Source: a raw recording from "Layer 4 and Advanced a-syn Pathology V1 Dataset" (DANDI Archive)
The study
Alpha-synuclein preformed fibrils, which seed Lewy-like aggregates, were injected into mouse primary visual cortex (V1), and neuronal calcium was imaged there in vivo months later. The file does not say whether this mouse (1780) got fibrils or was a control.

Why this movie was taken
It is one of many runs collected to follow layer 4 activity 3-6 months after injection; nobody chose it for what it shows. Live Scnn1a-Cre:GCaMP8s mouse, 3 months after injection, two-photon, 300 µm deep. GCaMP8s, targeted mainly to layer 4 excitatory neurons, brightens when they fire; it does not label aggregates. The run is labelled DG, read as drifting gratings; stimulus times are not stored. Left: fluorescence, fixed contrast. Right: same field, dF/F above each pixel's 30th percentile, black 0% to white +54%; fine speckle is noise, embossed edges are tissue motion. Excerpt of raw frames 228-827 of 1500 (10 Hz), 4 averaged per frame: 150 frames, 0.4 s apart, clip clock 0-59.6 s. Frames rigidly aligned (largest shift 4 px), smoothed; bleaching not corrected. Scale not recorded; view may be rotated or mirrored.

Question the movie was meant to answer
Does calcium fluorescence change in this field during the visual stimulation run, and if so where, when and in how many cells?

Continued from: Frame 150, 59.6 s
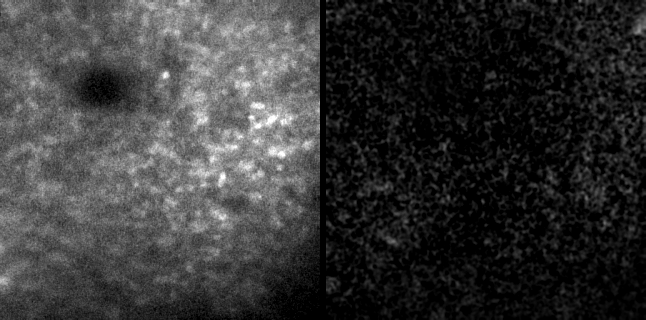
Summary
Layer 4 excitatory neurons receive visual thalamic input and pass it on to layers 2/3. Their spikes admit calcium, which GCaMP8s reports as rapid brightening followed by decay. Here, small and changing subsets fired over a fluctuating shared signal. About three compact profiles were active at 0.0 s. The shared signal started about 20% high, dropped at 2.4 s, rose near 3.6 and 5.2 s and recurred irregularly, with steps of roughly 10-15% and quiet periods such as 19.2, 30.8 and 48.4 s. The added light was mostly diffuse: cell contrast grew much less than the field, which argues against simple gain. Synchronous neuropil activity or a shift in focal depth could cause it. Movement clearly accompanied some rises, most strongly at 44.8-46.0 s, but not all.

The most repeatedly active site was beside the small dark gap (2.4-2.8, 13.6-15.2, 22.8 to about 28, 45.6-47.2, 49.2-50.0, 53.6-55.6 and 58.8-59.2 s). Other clear transients were beyond the densely labelled group (22.4 s), in the sparsely labelled tissue (largest at 26.0 s, about 60% above its surroundings) and in an adjoining pair (41.6 s). Recruitment was fullest at 25.6-26.4 s, with seven or so profiles, and nearly as full at 46.8 and 49.2 s. The edge patch brightened repeatedly, most at 53.6-54.0 s. By 59.6 s most of the field was quiet.

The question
Partly answered. Calcium fluorescence does change during the run. Local transients stand out at 14.0, 22.4, 23.2, 26.0, 41.6, 46.8, 49.2 and 54.4 s, in the densely labelled group, beyond it and in the sparsely labelled tissue. About two dozen sites changed at some time, usually only a few at once and at most around seven clearly. This is not a cell count, because somata and processes cannot be reliably separated without a scale or segmentation. The field-wide rises are real intensity changes but not clearly neural, and a spontaneous run from another mouse shows shared fluctuations of similar size (standard deviation about 5%, against 6% here), so they are not evidence of grating drive. Without stimulus times or known treatment, the movie cannot show grating responses or an alpha-synuclein effect.

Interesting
1. Bright labelling did not by itself predict transients: most profiles in the densely labelled group stayed near baseline, although the most repeatedly active site is itself brightly labelled. High indicator level, steadily raised calcium or few spikes could explain the quiet ones. I am fairly sure of the mismatch, not its cause, and a high baseline can itself shrink dF/F. Test with a calcium-insensitive co-label, segmented traces and targeted electrophysiology.

2. Shared rises were irregular and sometimes regionally uneven. The vessel interior rose by the same fraction as nearby tissue, so it is no indicator-free reference; neuropil signal is known to spread into vessel lumens [PMC5519560]. The diffuse added light fits neuropil activity, perhaps arousal-linked, since strong neuropil signals occur with these indicators [PMC10060165]. My confidence is low because depth shifts fit too. Test with a static red reference, and running and pupil recordings.

3. Some sites fired again and again. The one beside the small dark gap returned in about seven bouts at irregular intervals, always at the same place, while a neighbour rose separately at 18.0 s. Many bouts outlasted the roughly 0.14 s half-decay of GCaMP8s in V1 [PMC10060165], so they probably reflect sustained spiking. This could mean a repeatedly preferred stimulus or a generally active cell. Confidence is fairly high that the site is one structure, low that it is a soma. Test by tracking segmented cells across repeated, timestamped gratings.

